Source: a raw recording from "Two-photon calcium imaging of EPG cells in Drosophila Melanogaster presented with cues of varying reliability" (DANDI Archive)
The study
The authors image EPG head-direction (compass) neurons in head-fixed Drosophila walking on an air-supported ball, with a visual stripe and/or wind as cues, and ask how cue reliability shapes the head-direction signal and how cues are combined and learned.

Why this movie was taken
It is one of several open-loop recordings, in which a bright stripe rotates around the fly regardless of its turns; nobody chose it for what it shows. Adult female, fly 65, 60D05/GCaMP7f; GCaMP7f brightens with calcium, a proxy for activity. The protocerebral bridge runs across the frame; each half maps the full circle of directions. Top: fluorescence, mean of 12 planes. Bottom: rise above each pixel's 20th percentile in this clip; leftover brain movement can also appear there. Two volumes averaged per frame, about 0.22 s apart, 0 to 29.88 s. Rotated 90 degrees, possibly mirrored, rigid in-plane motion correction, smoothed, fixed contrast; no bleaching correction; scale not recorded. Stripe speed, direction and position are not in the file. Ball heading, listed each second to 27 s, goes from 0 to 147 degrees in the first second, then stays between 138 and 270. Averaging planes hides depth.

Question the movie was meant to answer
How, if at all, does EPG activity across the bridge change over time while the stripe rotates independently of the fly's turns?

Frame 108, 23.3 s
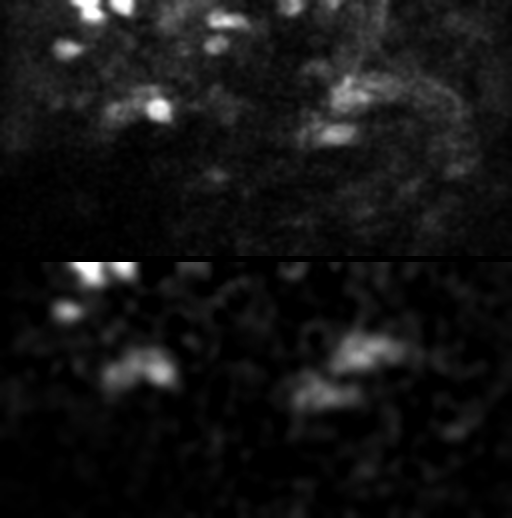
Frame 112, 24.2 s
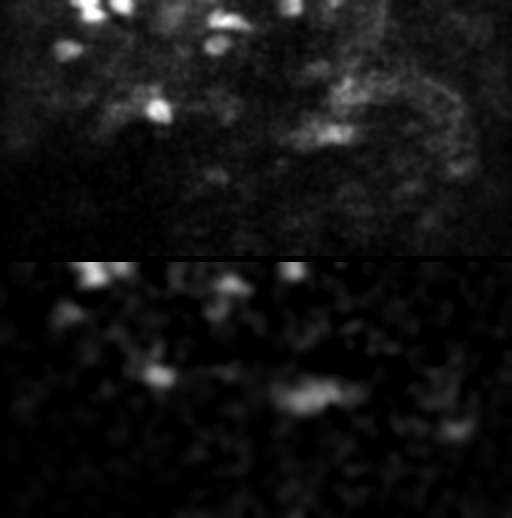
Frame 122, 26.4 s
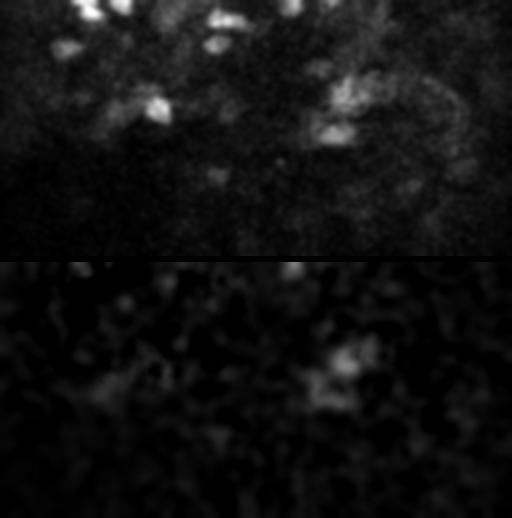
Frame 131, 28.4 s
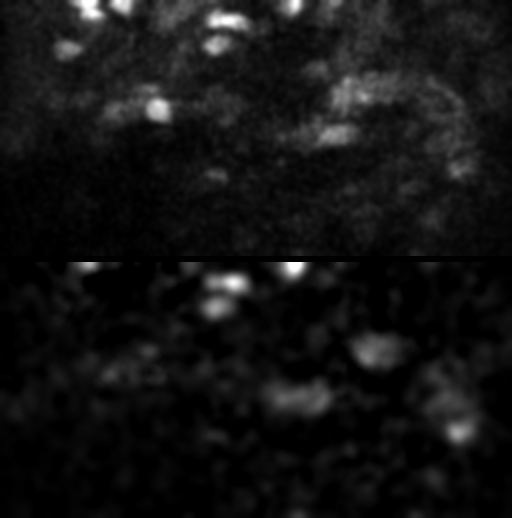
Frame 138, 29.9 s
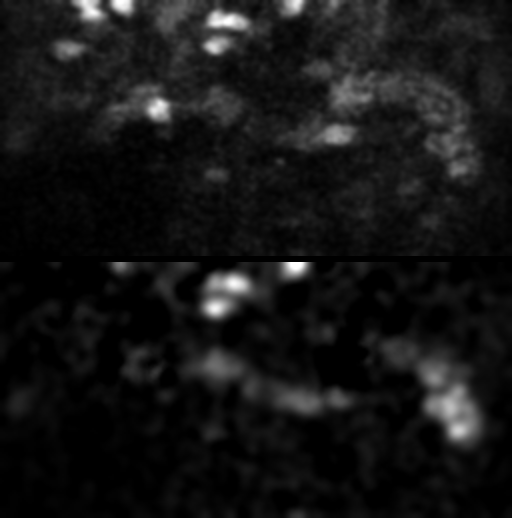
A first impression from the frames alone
EPG activity fills much of the compass map with several peaks, then re-forms at a position hardly used before. Seen: from 27.3 s the medial end dominates. At 28.1 s the lateral end is strongest. At 28.4 s the medial end, a farther-out arch site and the lateral end are all active. At 29.0 s the inner arch and a beaded chain down the outer arch are bright together, with the other half's outer patch. By 29.9 s the inner arch is nearly dark and the outer arch and lateral end dominate. Established: broad inhibition normally enforces one bump. Inference: this could be a fast rotation blurred by GCaMP7f decay, or a short state in which competition is weak and the bump is re-seeded elsewhere. The two differ in whether the peaks rise in sequence along the map or independently. The weak, contested bump at 26.4 s, against the listed turn, may be the beginning of this loss of control.

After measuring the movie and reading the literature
Compass bump shifts to neighbour, with brief spread
Several bright spots at the end of this fly compass recording are partly one direction signal that the bridge shows twice; its peak shifts to a neighbouring direction while weaker activity spreads round most of the ring for about one second, for an unknown reason.

Three tests this claim needs cannot be run: heading and stripe position for the event, single volumes, and single planes. So cause and mechanism are open, and this is one event in one fly.

The compass repeats the circle of directions in each half of the protocerebral bridge, so one direction appears at two places (published). In this fly, outside the event, the left patch follows the inner arch (r 0.85-0.93 in each of two movies) and the medial end follows the lateral end (0.80 and 0.59). The midline follows the outer arch less well (0.31-0.72). The medial and lateral spots at 28.1-28.4 s are therefore expected together and are not in themselves rival peaks.

The pixels support the first reader's description. In frames 132-136 most of the inner arch, the outer arch, the left patch and the midline brighten by 4 to 10 noise units and the medial end falls; the innermost arch does not change, and neither do background regions. Both halves take part, which argues against depth movement, though averaged planes cannot exclude it completely.

Folded on the ring, the peak moves 8, 7, 6, 5 from frame 125 onward, and 20 of 20 steps are at most one bin. That is weak evidence, because 43 of 116 such runs in this movie also pass. A better test compares models: a single bump free to move fits frames 128-136 with a total chi-square of 97, against 203 for a fade from old to new position and 173-179 if the old inner-arch state is added. The single bump still fits imperfectly, and frame 136 favours the fade.

What remains is a pedestal lasting about one second. The least active phase is among the six highest of 274 frames at 132-135, but not at 136. Vector strength falls to 0.17-0.26, a level also reached in five other frames of this movie at lower activity. The fitted bump itself is not wide; the spread is in the floor. A single sweep blurred by decay does not explain a signal that keeps rising, but rapid back-and-forth movement within frames could. A second bump of amplitude 0.4 beside 0.7 would have been found in 32 of 40 simulations and was found in 0 of 7 frames 131-137; a second bump of 0.2 would usually be missed.

Paired sites occur in 5 of 5 other movies, runs of broad activity in 1 of 5 (the same fly), and the full sequence in none. The source paper treats bump width as variable and mentions rotating-stripe data in a figure I could not see. A shifting bump with a brief pedestal is the best reading, at about 0.6, and of low interest.

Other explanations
1) Fast or back-and-forth rotation blurred by averaging and GCaMP7f decay, about 0.2. For: broad trail; each frame averages two volumes. Against a single sweep: inner arch rises from 0.40 to 0.54 over frames 131-135, while signals in this fly can fall below 25% in two frames; an AR(1) correction with an assumed factor of 0.6 leaves both arches driven. Needs single volumes; not available.
2) A second, independent component or reseeding, about 0.15. For: dips between inner arch and outer sites at 131 and 134; residual misfit of the single bump. Against: two-bump criterion met in 0 of 7 frames 131-137 (delta chi-square 1.1-10.9, threshold 11.3). Simulated power: 32 of 40 for a second bump of amplitude 0.4 beside 0.7, 40 of 40 at 0.6, but 5 of 40 at 0.2; 1 of 40 false positives. So a weak component is not excluded. Frames 118, 119 and 138 and 33 frames of the same fly's other movie met the criterion; I did not run it on other flies.
3) Depth movement or registration, about 0.05. Against: matching change in the other half and midline, opposite change medially, stable controls. Single planes are unavailable, so not fully excluded.
4) Common trial-end event, below 0.05: no shared change in the other open-loop movies.

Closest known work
Nearest, opened: PMC5440168. EPG activity in the bridge forms one bump per side, moving in parallel like windshield wipers. Same: paired sites moving together. Differs: no one-second ring-wide pedestal in the passages read; bump width there was flat across turn speeds. PMC12321575 (opened): same dataset; bump width varies with cue informativeness, as averages. Differs: not a single brief episode. PMC9584540 (not opened; abstract listing): theory of multi-bump networks. Left as new: only one brief raised pedestal during one shift, cause unknown.

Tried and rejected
Shared trial-end transient: none seen. In-plane motion, saturation, start artefact: not at these frames. Pure fade between old and new place: fits worse overall, except frame 136. Strong second bump: criterion not met at 131-137, with power shown by simulation; a weak one remains open. Somata do not decide: of three usually active with the inner arch, one rose (z 5.3), one slightly (2.3), one not (-0.7), all weakly; identities unknown. Ordered stepping as proof: dropped, as 43 of 116 runs pass. Unavailable: single planes, single volumes, stripe position, heading after 27 s, later frames.

